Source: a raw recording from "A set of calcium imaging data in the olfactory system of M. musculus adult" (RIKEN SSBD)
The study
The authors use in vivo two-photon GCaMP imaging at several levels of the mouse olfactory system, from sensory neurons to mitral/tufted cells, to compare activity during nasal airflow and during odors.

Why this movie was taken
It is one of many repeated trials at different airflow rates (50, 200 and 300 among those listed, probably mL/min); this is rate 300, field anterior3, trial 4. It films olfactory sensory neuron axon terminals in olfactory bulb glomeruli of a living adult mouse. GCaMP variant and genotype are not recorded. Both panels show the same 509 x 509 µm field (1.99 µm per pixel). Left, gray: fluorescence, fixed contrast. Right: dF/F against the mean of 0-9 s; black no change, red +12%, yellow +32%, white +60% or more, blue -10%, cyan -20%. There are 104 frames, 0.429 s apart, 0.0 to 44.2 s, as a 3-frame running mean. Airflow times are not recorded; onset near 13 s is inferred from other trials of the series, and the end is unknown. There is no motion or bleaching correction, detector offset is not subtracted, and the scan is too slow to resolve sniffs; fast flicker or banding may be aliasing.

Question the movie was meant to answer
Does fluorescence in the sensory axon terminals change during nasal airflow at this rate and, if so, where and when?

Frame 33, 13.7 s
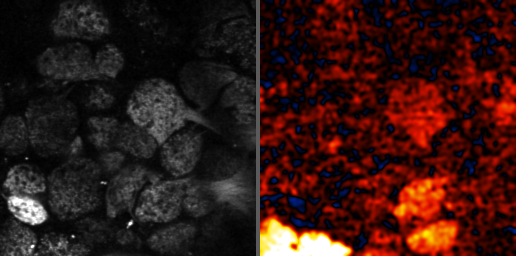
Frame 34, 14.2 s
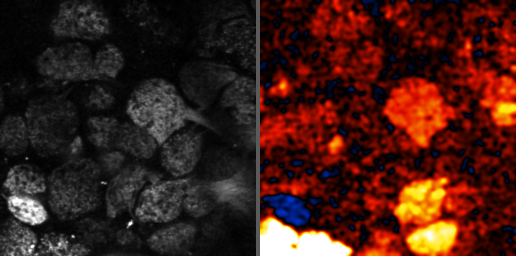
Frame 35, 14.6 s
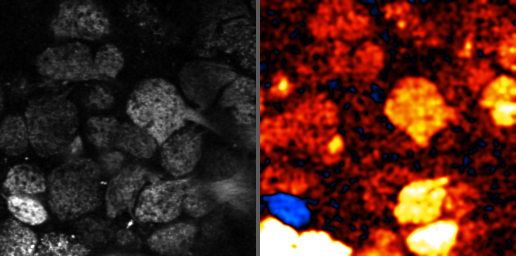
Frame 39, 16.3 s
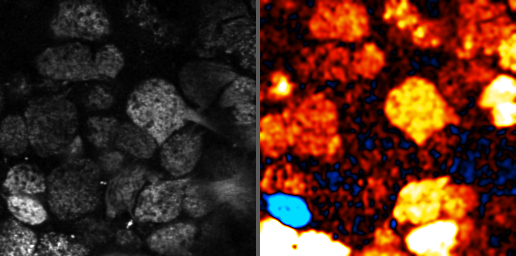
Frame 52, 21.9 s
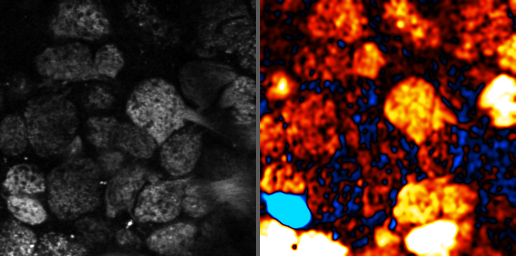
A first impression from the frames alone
A sensory after-response outlasts the inferred airflow by about 21 s and has two phases. Frames: after the general collapse it drops from about 60% to about 35% by 25.3 s, holds near 35% until about 30.5 s, then eases to about 20% by 44.2 s, while the adjoining glomerulus is near rest by about 27 s. Inference: the quick first drop suggests a flow-locked part that stops and a separate persistent part. Slow indicator release cannot easily explain a plateau beside a neighbour with the same indicator. Candidates are prolonged transduction, odor retained in mucus and seen by one receptor, or slow calcium extrusion; a very local focus change is the main artefact. The notes say it recurs in other trials.

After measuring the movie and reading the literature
One smell-input glomerulus stays lit after airflow ends
When the air stream through a mouse's nose apparently stops, most smell-nerve endings in the filmed patch go quiet within a few seconds, but one cluster keeps about half of its signal and loses it only slowly over the next twenty seconds, in all five repeats filmed at the two higher flow rates.

The after-response is real and repeatable; its division into two phases, and its cause, are not established.

The movie shows sensory axon terminals in olfactory bulb glomeruli. Many brighten together near 13.5 s and fall together near 24 s, read as the end of airflow, although no stimulus trace exists. One glomerulus at the right edge falls with the rest but not fully. In the dF/F panel, decoded with an assumed colour map, it reads about 0.58 during flow (near the display ceiling), 0.41 at 25.3 s, 0.36 at 30.5 s and 0.21 at 44.2 s; the touching glomerulus is at 0.03 by 27 s.

It repeats in 5 of 5 trials at rates 300 and 200, where it keeps 0.44-0.67 of its flow level at 27-30 s and 0.17-0.39 at 42-45 s, depending on trial and background reference. Across the field, the four brightest tiles at 30-38 s lie in it in 6 of 6 movies. Of the flow-active tiles elsewhere, at most 3 of 114 keep over 40% by then. At rate 50 the tail is weak and depends on the reference. All of this is one glomerulus in one animal.

Lateral drift reaches 0.7 pixel, but a simulated two-pixel shift changes the region by at most 2%; the gray image does not saturate. The running mean blurs about 1.3 s, far less than the tail. A small axial shift is untested.

Measurements against the first reading: fast plus slow decay beats one exponential clearly in only 5 of 25 fits. The 25-30 s plateau is flat or falling depending on the reference, because the background dips in flow and recovers then. The first drop is deepest beside the active neighbour, so part of it may be stray light. Still, the tail extrapolated back to 24 s falls short of the flow level in 5 of 5 trials. Slow recovery is not exclusive either: a stronger lower-left glomerulus is raised at 27-30 s, yet at baseline by 42 s.

I prefer continued sensory drive to one receptor channel, from retained odour or slow shut-off (0.55, inferred). Slow calcium clearance in these axons is the main rival (0.25). The nearest paper opened reports prolonged receptor-axon calcium in flies; mice lacking NCKX4 have slowed termination, and a recent mouse study states that sensory activity largely ceases after odour. What is left as new is a normal-looking mouse case with an adjoining control. The source paper could not be read, and its Figure 1D may already plot this. Charcoal-filtered air, longer recording and nerve stimulation would decide.

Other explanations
1. Slow calcium extrusion, buffering or indicator level in these axons. For: glomerulus-specific; a single slow decay fits most single trials as well as two phases (20 of 25 fits without dAIC > 4); the lower-left glomerulus shows that decay speed varies between glomeruli. Against: the initial fall below the extrapolated tail (5 of 5 trials, part of it possibly neighbour light); the flat weak tail in 50_4. About 0.25.
2. Local axial displacement. For: in-plane drift starts with flow and recovers slowly on a similar course. Against: late texture correlates 0.96 with baseline (base-base 0.98), touching glomerulus at rest, synthetic lateral shift at most 2%. Only lateral shift could be tested; no z-stack. About 0.07.
3. Airflow does not stop at 24 s, or ordinary breathing goes on carrying odour, and this glomerulus is the most sensitive. For: end inferred only. Against: the signal declines steadily. About 0.08.
4. Haemodynamic or background change. It shapes the 25-30 s 'hold' (background dips by up to 0.2 and recovers then), but is too small and too widespread for the tail. About 0.05 as cause.
5. Projection, averaging, decoding: single plane, no projection; the 3-frame running mean blurs about 1.3 s and cannot make a 20-s tail; the panel's 0.60 ceiling hides the true size of the first drop; saturation and repeated frames excluded in the gray panel.

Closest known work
Nearest: PMC5960692 (opened): in Drosophila, receptor-neuron axon calcium is classed as on, off or 'prolonged', with glomerulus- and odour-specific responses outlasting a 10-s odour. Same: prolonged presynaptic sensory calcium in particular glomeruli. What is left: an adult mouse glomerulus, nasal airflow without a recorded odour, an adjoining glomerulus as control.
PMC8092659 (opened): states that loss of exchanger NCKX4 greatly prolongs the mouse receptor-neuron response beyond the odour, with sodium-channel inactivation. Same: slow shut-off as a mechanism. Differs: knockout, not one glomerulus.
PMC13066794 (opened): post-odour responses in mouse mitral/tufted glomeruli; says sensory neuron activity largely ceases after odour offset. Differs: postsynaptic; its general statement is opposite to this glomerulus.
PMC7073388 (opened): homologous mouse TAAR glomeruli had similar decay times; compares pairs of the same receptor, not different ones.
PMC6175855 (opened): one optogenetically driven sensory glomerulus; neuropil follows light with high fidelity, interneurons can outlast it by seconds.
PMC6597857 (opened): single-inhalation responses; prolonged excitation in mitral/tufted cells outlasts any sensory input.
PMC4585128 (opened), PMC6768483, PMC9352350: passages read, no comparable tail found.
PMC2227320 (mechanosensitivity): not available.

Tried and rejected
Two separate phases as established: withdrawn, 5 of 25 fits only and possible neighbour light in the fast part. Flat hold at 25.5-30.5 s: slope changes sign with the reference. Bi-exponential fit of the 300-trial mean: fast term meaningless. Lateral drift and saturation as sources: rejected. Texture test for focus: negative but weak for small axial shifts. Division by the lower glomerulus, or by the glomerulus below the large central one, is invalid during flow because both respond. The glomerulus is not alone in having any tail: lower-left stays up at 27-30 s, and the bright suppressed one stays 0.10-0.13 below baseline then (300 and 200 trials). My earlier '10-14 SD' for the main movie is corrected to 9-14 (9.3-13.5).

